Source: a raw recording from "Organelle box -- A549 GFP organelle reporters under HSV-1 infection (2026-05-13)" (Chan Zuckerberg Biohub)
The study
Live A549 human lung adenocarcinoma cells, each well carrying one of eight GFP-tagged organelle markers, are left uninfected or given mCherry-tagged herpes simplex virus 1 (HSV-1) at MOI 3 and imaged on a spinning-disk confocal.

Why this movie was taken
It is one field of many in a collection pairing organelle reporters with label-free imaging during infection, and was not chosen for what it shows. This is infected well C4 (16 fields); uninfected well D4 (9 fields) is the control for this marker. Top left: GFP-tagged EEA1, marking early endosomes, as a maximum projection that may not span the cells' whole depth. Top right: label-free phase, one plane. Bottom left: viral mCherry, which fills infected cells, one plane. Bottom right: Hoechst (DNA), one plane. Eight frames, at 0, 3, 6, 9, 12, 15, 18 and 21 h after virus was added; 0.352 µm per pixel. Cells can move, divide or detach unseen between frames. Fluorescence is shown at reduced size, with fixed contrast and gamma 0.7; the brightest parts can saturate. Bleaching, drift and focus are not corrected. Fields of one well may overlap and are not independent replicates.

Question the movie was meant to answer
What, if anything, changes in the EEA1 signal, cell shape, nuclei and viral mCherry over 21 h after virus is added, and when?

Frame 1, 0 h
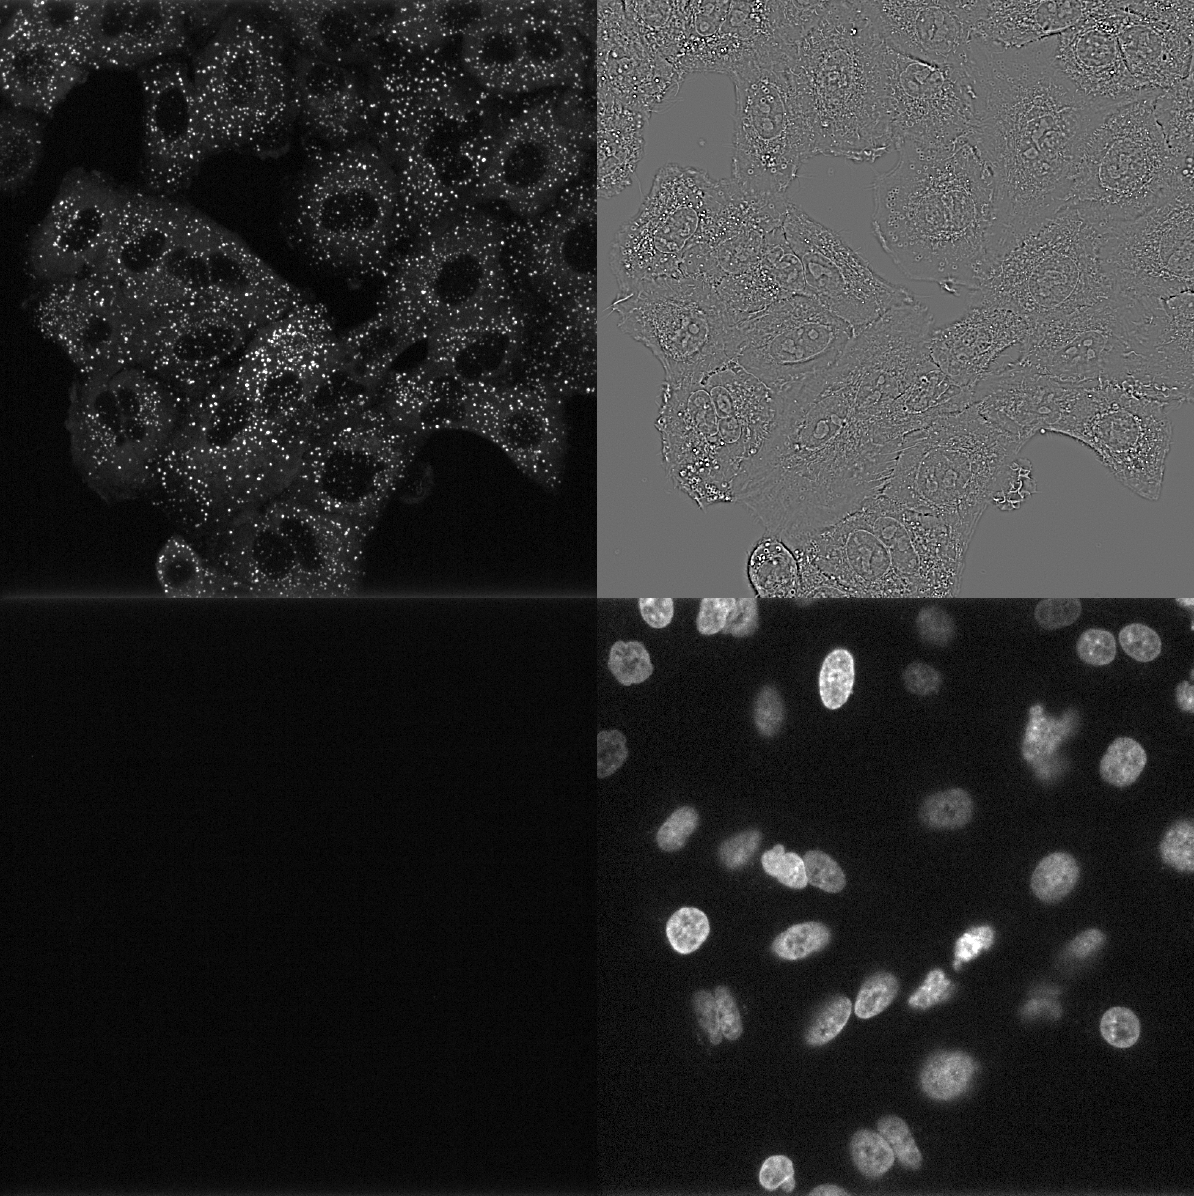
These A549 cells, lung epithelial tumour cells, sort what they internalise through early endosomes. EEA1 is known to bind endosomal membrane through Rab5-GTP and the lipid PI3P, and it tethers vesicles so that they can fuse. GFP-EEA1 puncta therefore report where this compartment is, while the diffuse haze is probably unbound cytosolic protein. HSV-1 is known to enter by fusing at the plasma membrane or after endocytosis. Its capsids then travel along microtubules to the nucleus, where viral genes are expressed and DNA is replicated. The experiment asks whether the endosomes, cell shape and nuclei change as that programme proceeds, with mCherry reporting productive viral expression.

At 0 h the cells look like a spread, adherent epithelium, joined in flat islands with open gaps and thin edges. EEA1 puncta are discrete and scattered through the cytoplasm, leaving nuclei dark, though puncta are denser beside the nucleus in one central cell. Most nuclei are oval with textured chromatin; a few are lobed or paired, and one cell at the lower border is rounded, so some irregularity precedes any viral effect. mCherry is at background, as expected before viral protein accumulates; this cannot show whether particles have already bound or entered.

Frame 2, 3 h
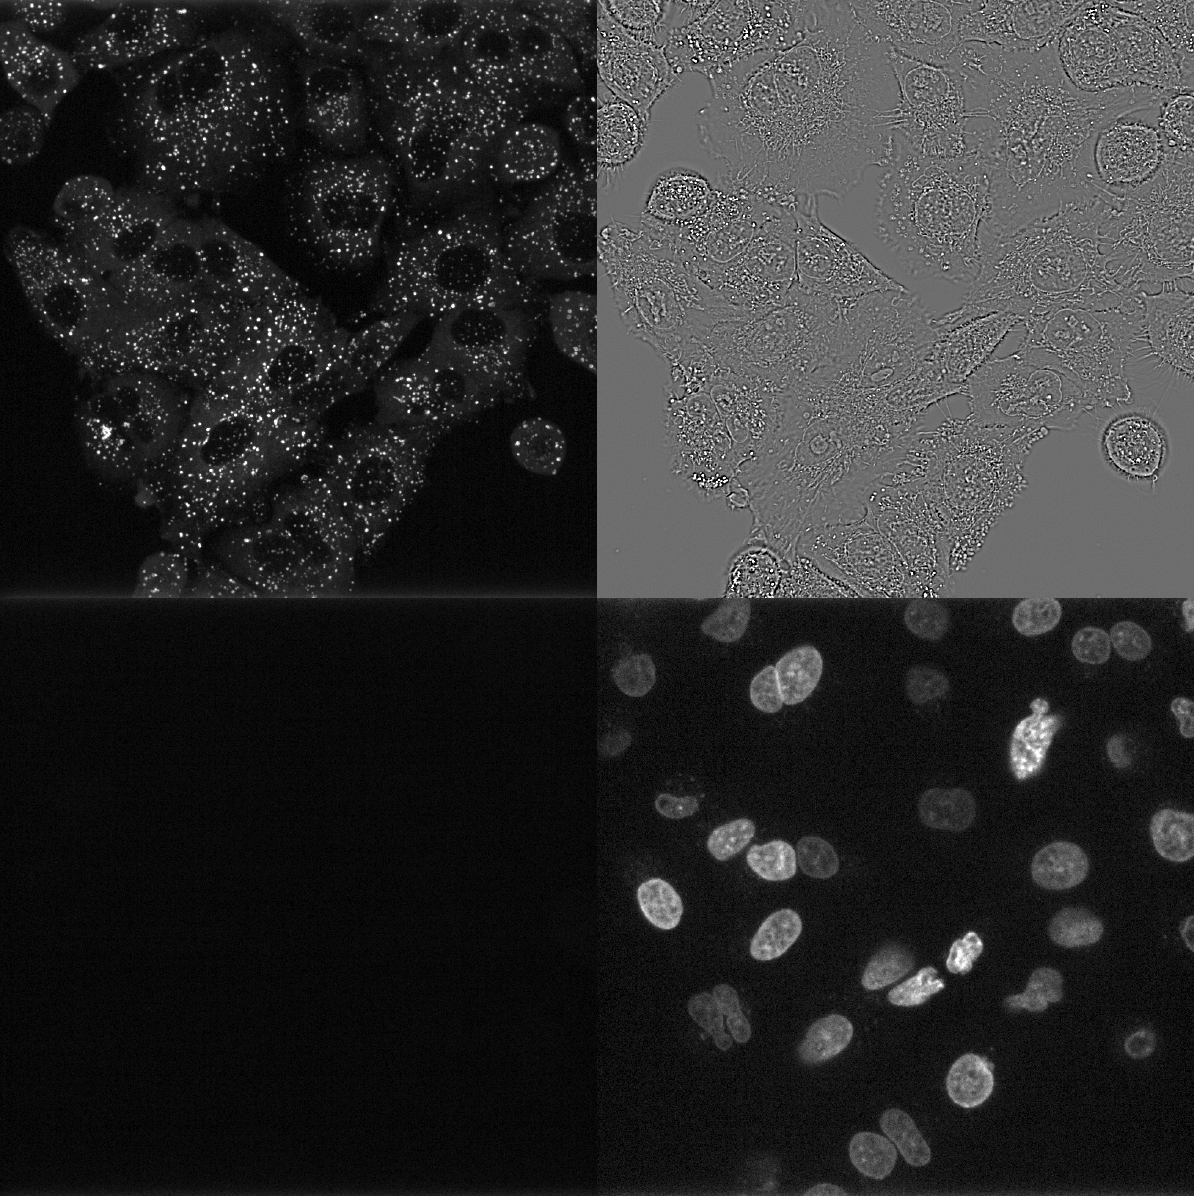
A subset of the A549 cells is pulling in its edges and rounding up, while most stay spread and some still extend, such as the broad cell now occupying part of the upper gap. The cell at the island's lower right tip has gone from a flat wedge to an isolated sphere, and cells near the upper right and on the left shoulder have rounded too; fine retraction fibres fringe several cells. Their nuclei look small, with DNA in a rim or crescent rather than in mitotic chromosomes, arguing against division. HSV-1 is known to weaken adhesion and push chromatin outward, so early infection is likely. The first viral expression is just emerging: mCherry is at background almost everywhere, but a trace stands above noise in the fringed right-edge cell and in the rounded left-shoulder cell. Uninfected fields show no such rounding by 3 h, which weighs against a shared handling stress, although one cell may still round for its own reasons and rounding shifts nuclei relative to the focal plane.

EEA1 endosomes remain discrete and dispersed in spread cells and persist in rounded ones, so the compartment is broadly intact. A bright cluster in the lobed-nucleus cell at lower left may be local endosome crowding or fusion, but it is one cell.

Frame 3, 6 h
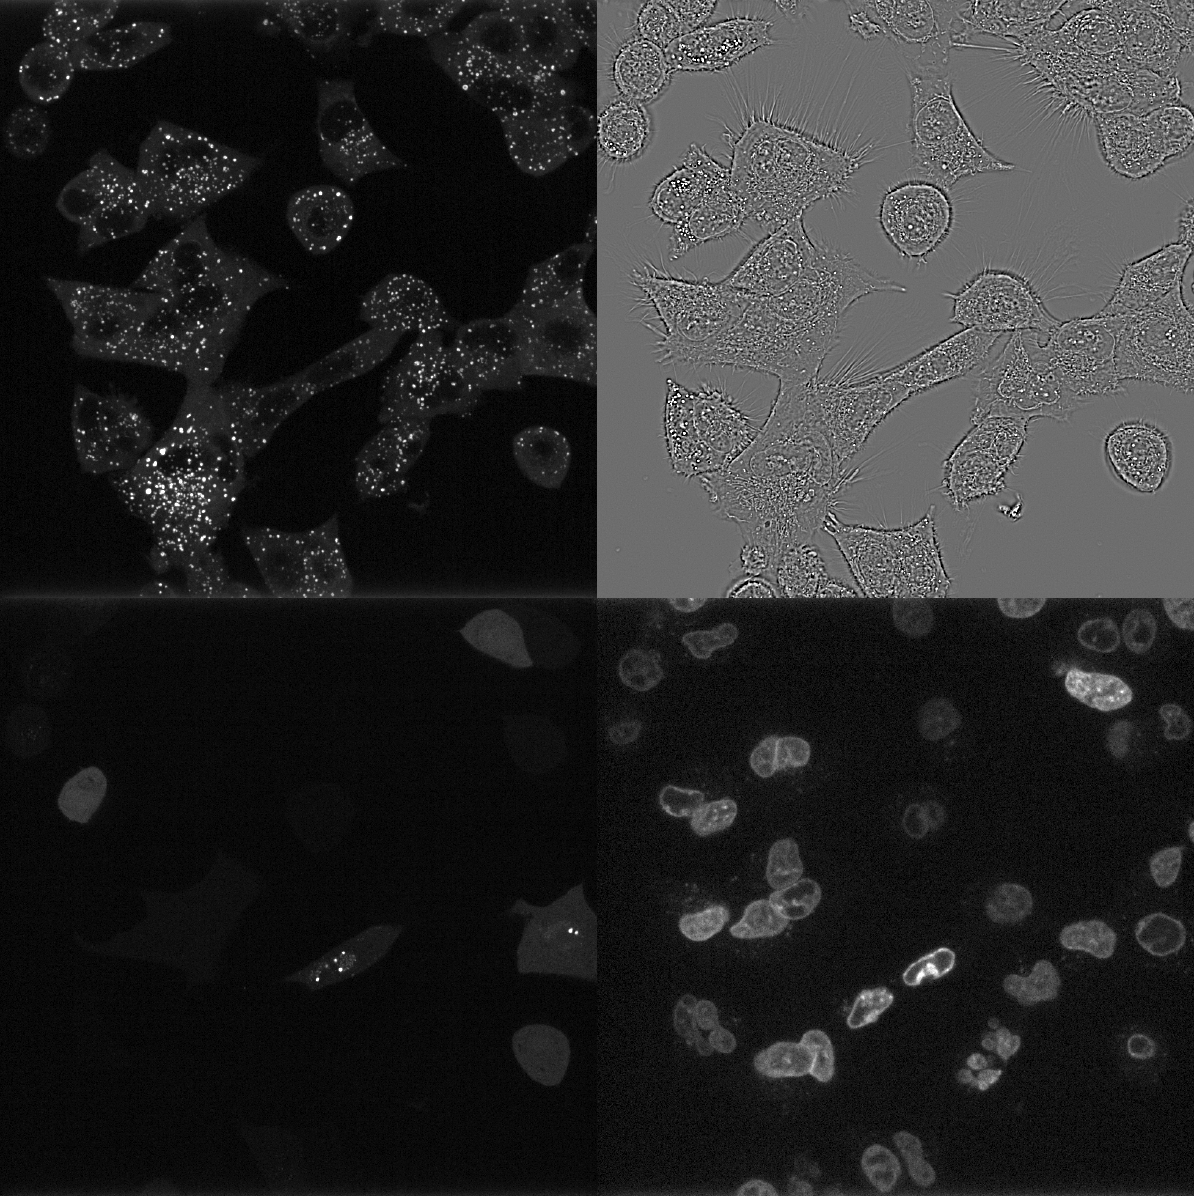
Viral gene expression is now plain in a subset of the A549 cells. mCherry is clear in about five, including the isolated sphere at lower right, and fainter in others. These bright cells have DNA pressed into a nuclear rim around a dark interior, fitting expanding viral replication compartments that displace host chromatin; in live Vero and B cells, compartment growth and chromatin marginalisation run together (PMC6832731). The sphere already had a DNA rim at 3 h, which strengthens the early-infection reading. Bright mCherry foci at the nucleus of the spindle-shaped cell and the right-edge cell may be viral assembly sites or aggregates.

The sheet has broken up: cells have contracted, leaving wide gaps and fringes of retraction fibres, whereas uninfected islands keep spreading over the same hours. Many contracted cells show little or no mCherry, so adhesion loss probably precedes detectable reporter.

The early endosome compartment is already shrinking across the field, not only in mCherry-bright cells. Punctate EEA1 signal has fallen by about 40% since 3 h with a similar number of nuclei, while uninfected fields change by less than 10%; overlap of puncta in contracted cells could account for part of this. Conversely, a low-mCherry cell at lower left has crowded, enlarged puncta, suggesting contraction has packed them together, endosome fusion or stalled maturation. The bright cluster seen at 3 h beside the lobed nucleus is gone.

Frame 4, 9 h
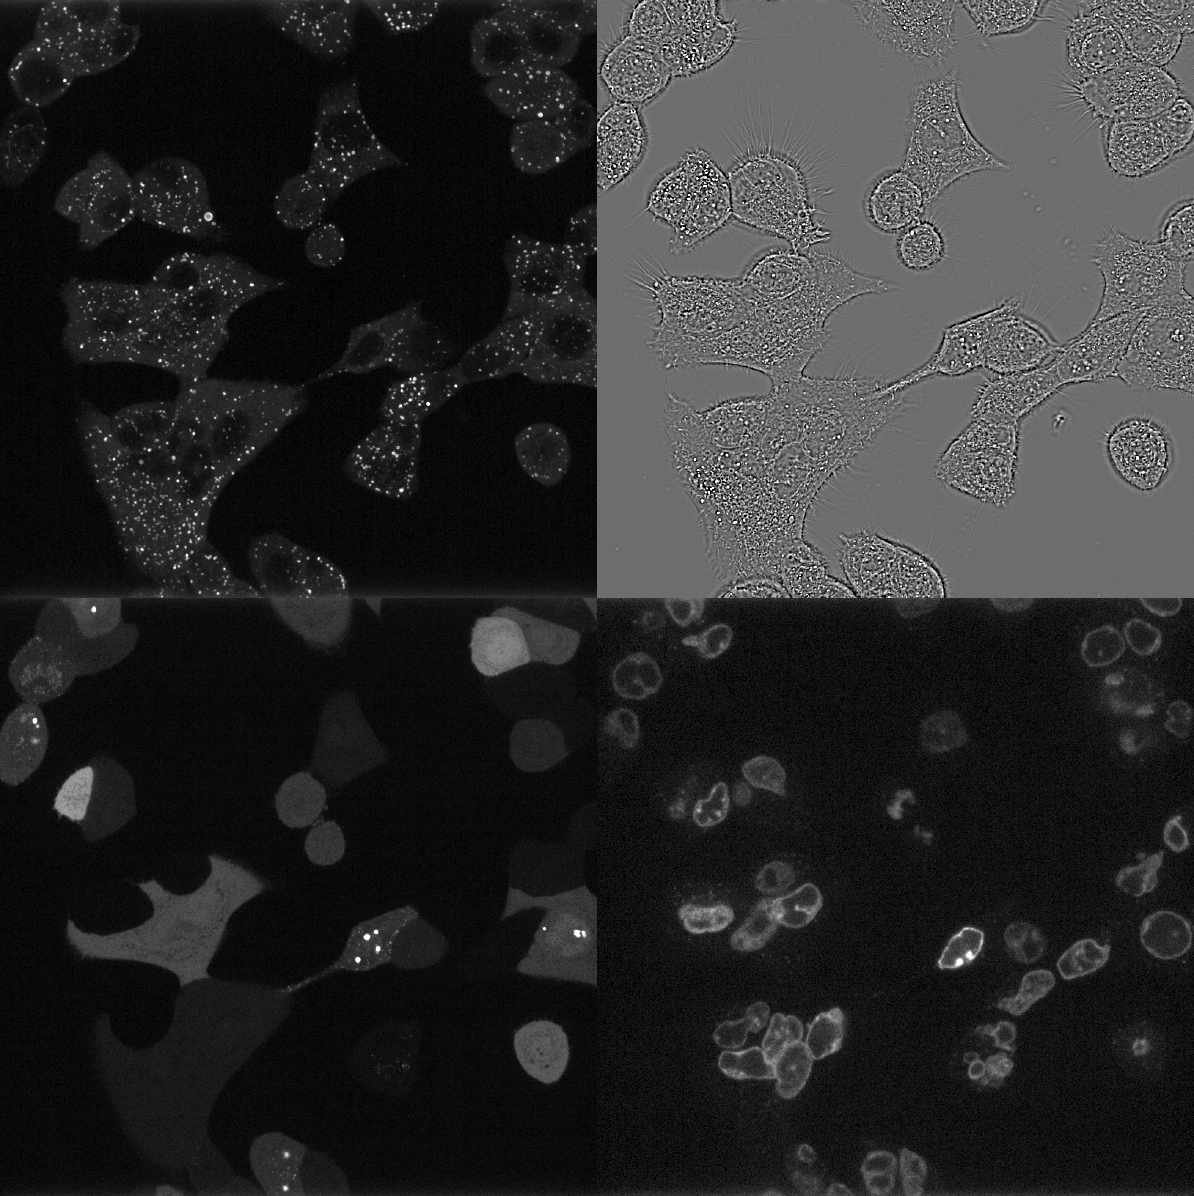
Viral expression has spread to most of the A549 cells, but out of step: mCherry is brighter in cells already positive and newly clear in many others, while abutting neighbours still differ sharply. More nuclei now have DNA at the rim around a dark interior, consistent with expanding replication compartments. Contraction continues, and the spindle-shaped cell has pulled its body toward its neighbour, leaving a thin tail.

The rounded cell near the upper centre has been replaced by two smaller spheres with matching mCherry. Division of an infected cell is possible, but their DNA looks irregular and unequal, so fragmentation or abnormal mitosis also fits.

At lower left, several nuclei have gathered within a broad body of even, weak mCherry, suggesting virus-induced cell fusion, although overlapping cells could look similar. Its crowded EEA1 endosomes have become smaller and dispersed, so stalled maturation, if present at 6 h, was not lasting. The mCherry-bright cell above retains many puncta, weakening a simple link between viral expression and EEA1 loss.

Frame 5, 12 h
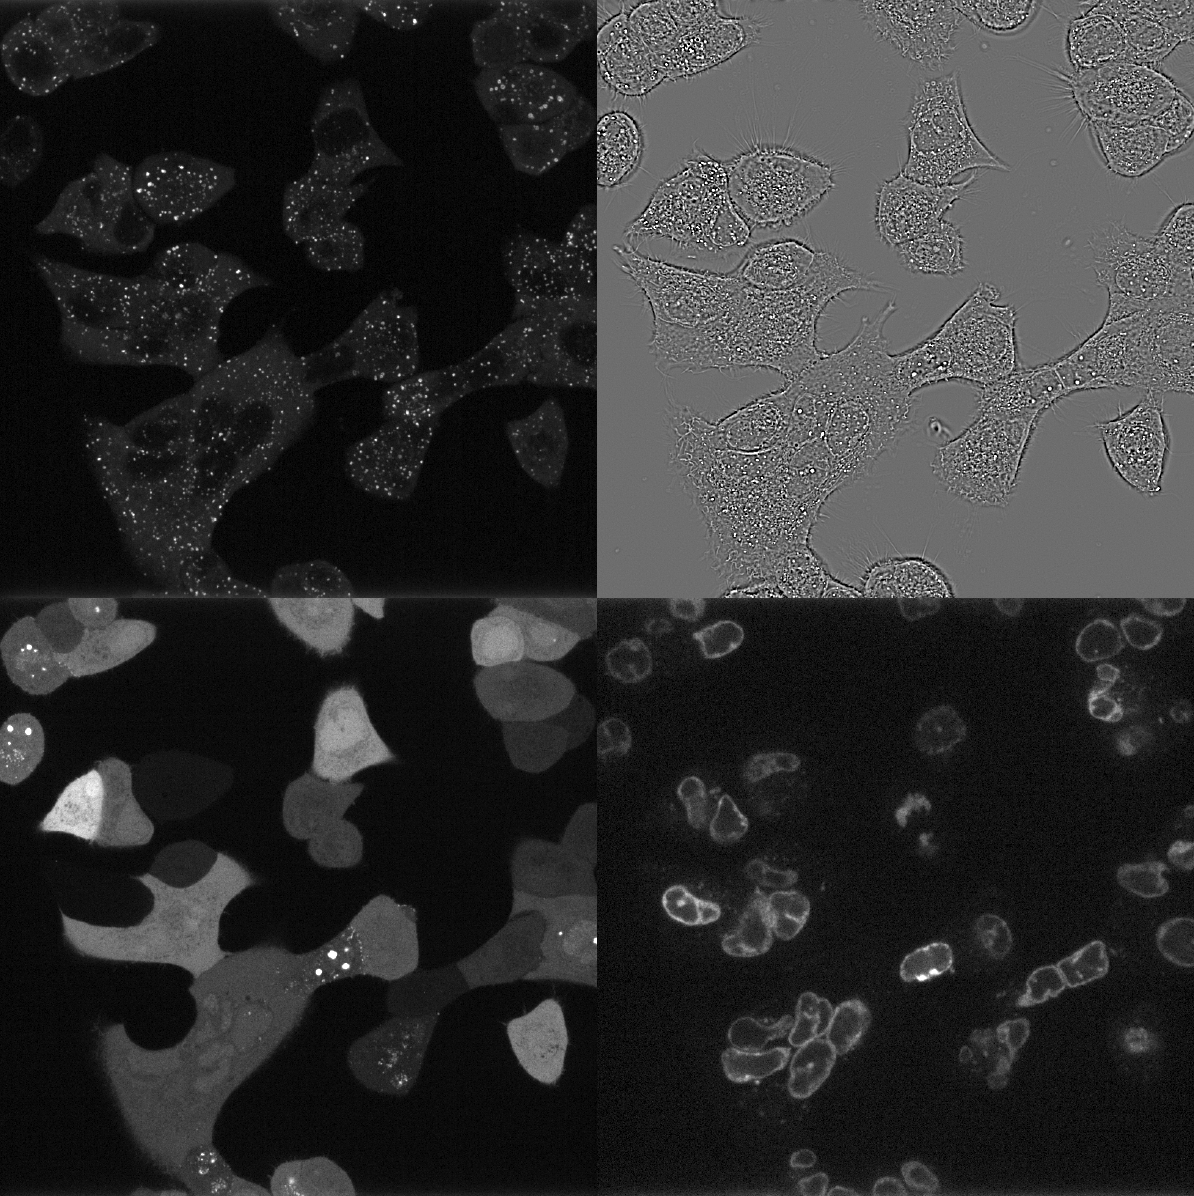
Viral gene expression is still accelerating, and by 12 h few of these A549 cells lack mCherry. The triangular upper-centre cell has gone from faint to among the brightest, a roughly tenfold rise in 3 h that shows how late and fast some cells switch on. The broad lower-left body has brightened evenly and its clustered nuclei share similar mCherry, strengthening the case for fusion; patterned nuclear domains are already slightly brighter than its cytoplasm, probably because reporter collects in or around replication compartments. mCherry specks along the spindle cell's border could be viral material gathering at the contact.

Rounding is partly reversible: the isolated sphere has respread into an angular cell while still mCherry-bright, so the earlier contraction was not simply progressive adhesion loss. The paired spheres have also flattened together, but their DNA remains in irregular clumps, making a completed normal division less likely.

The fastest viral expression comes with the sharpest endosome loss: the triangular cell has lost most of its bright EEA1 puncta as it switched on. Puncta have thinned by about a third in the multinucleate body and by about half in the respread cell, whereas the nearly mCherry-negative oval cell keeps bright ones. Less membrane-bound EEA1 in infected cells is the likeliest reading. Uninfected fields still hold dense puncta at 12 h, so imaging alone does not remove them, though spreading changes density and the response varies.

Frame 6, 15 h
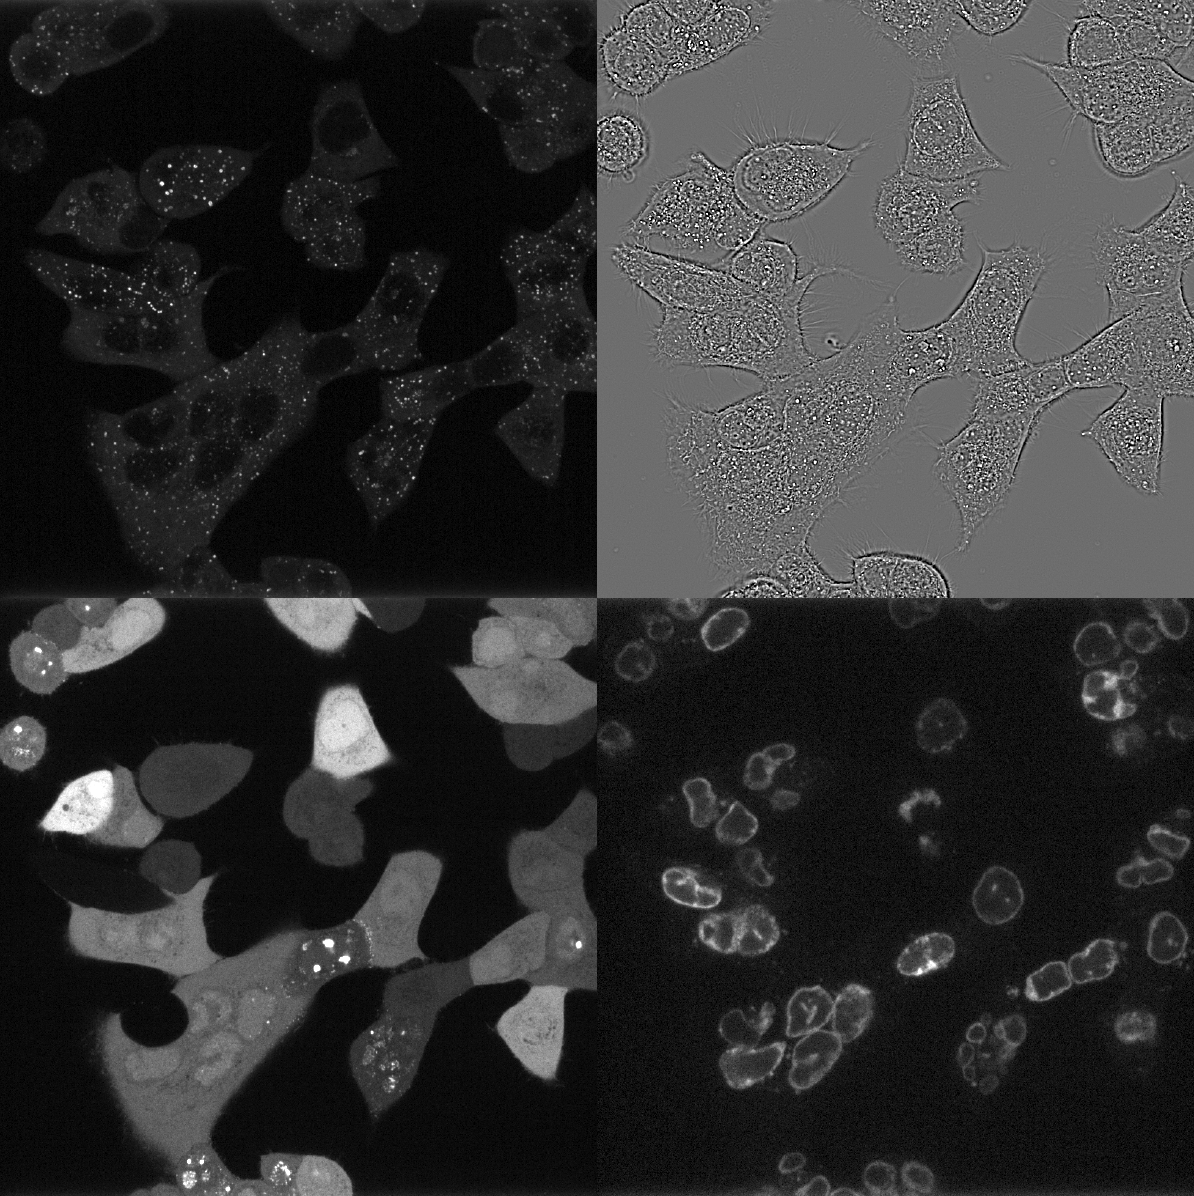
The late infection programme is deepening more than spreading, and the nucleus is where it shows. In the fused-looking body, mCherry stands out a little further from the cytoplasm in patterned nuclei, the pattern expected if reporter collects in or around replication compartments. The cell beside the spindle cell has a larger, rounder nucleus, fitting nuclear expansion, although flattening or focus could contribute.

The oval holdout has turned on mCherry, but the paired-lobe cell with clumped DNA has not brightened, suggesting stalled or failing expression. One elongated left cell is still mCherry-negative despite peripheral DNA, so a DNA rim alone is not proof of productive infection.

That cell keeps bright EEA1 endosomes while its mCherry-positive neighbour has lost almost all of its dispersed puncta and holds a few dim clumps beside its nuclei. The triangular cell likewise keeps only a faint juxtanuclear clump, so the EEA1 that remains on membrane in strongly infected cells is gathering near the nucleus. Its diffuse EEA1 has fallen much less than its puncta, which points to EEA1 leaving endosomes, or endosomes being lost, more than to bleaching. The oval cell's persistent puncta suggest a lag or variable response.

Adhesion partly recovers: the upper-right cell has spread to a point, and the former sphere now contacts the right-hand island.

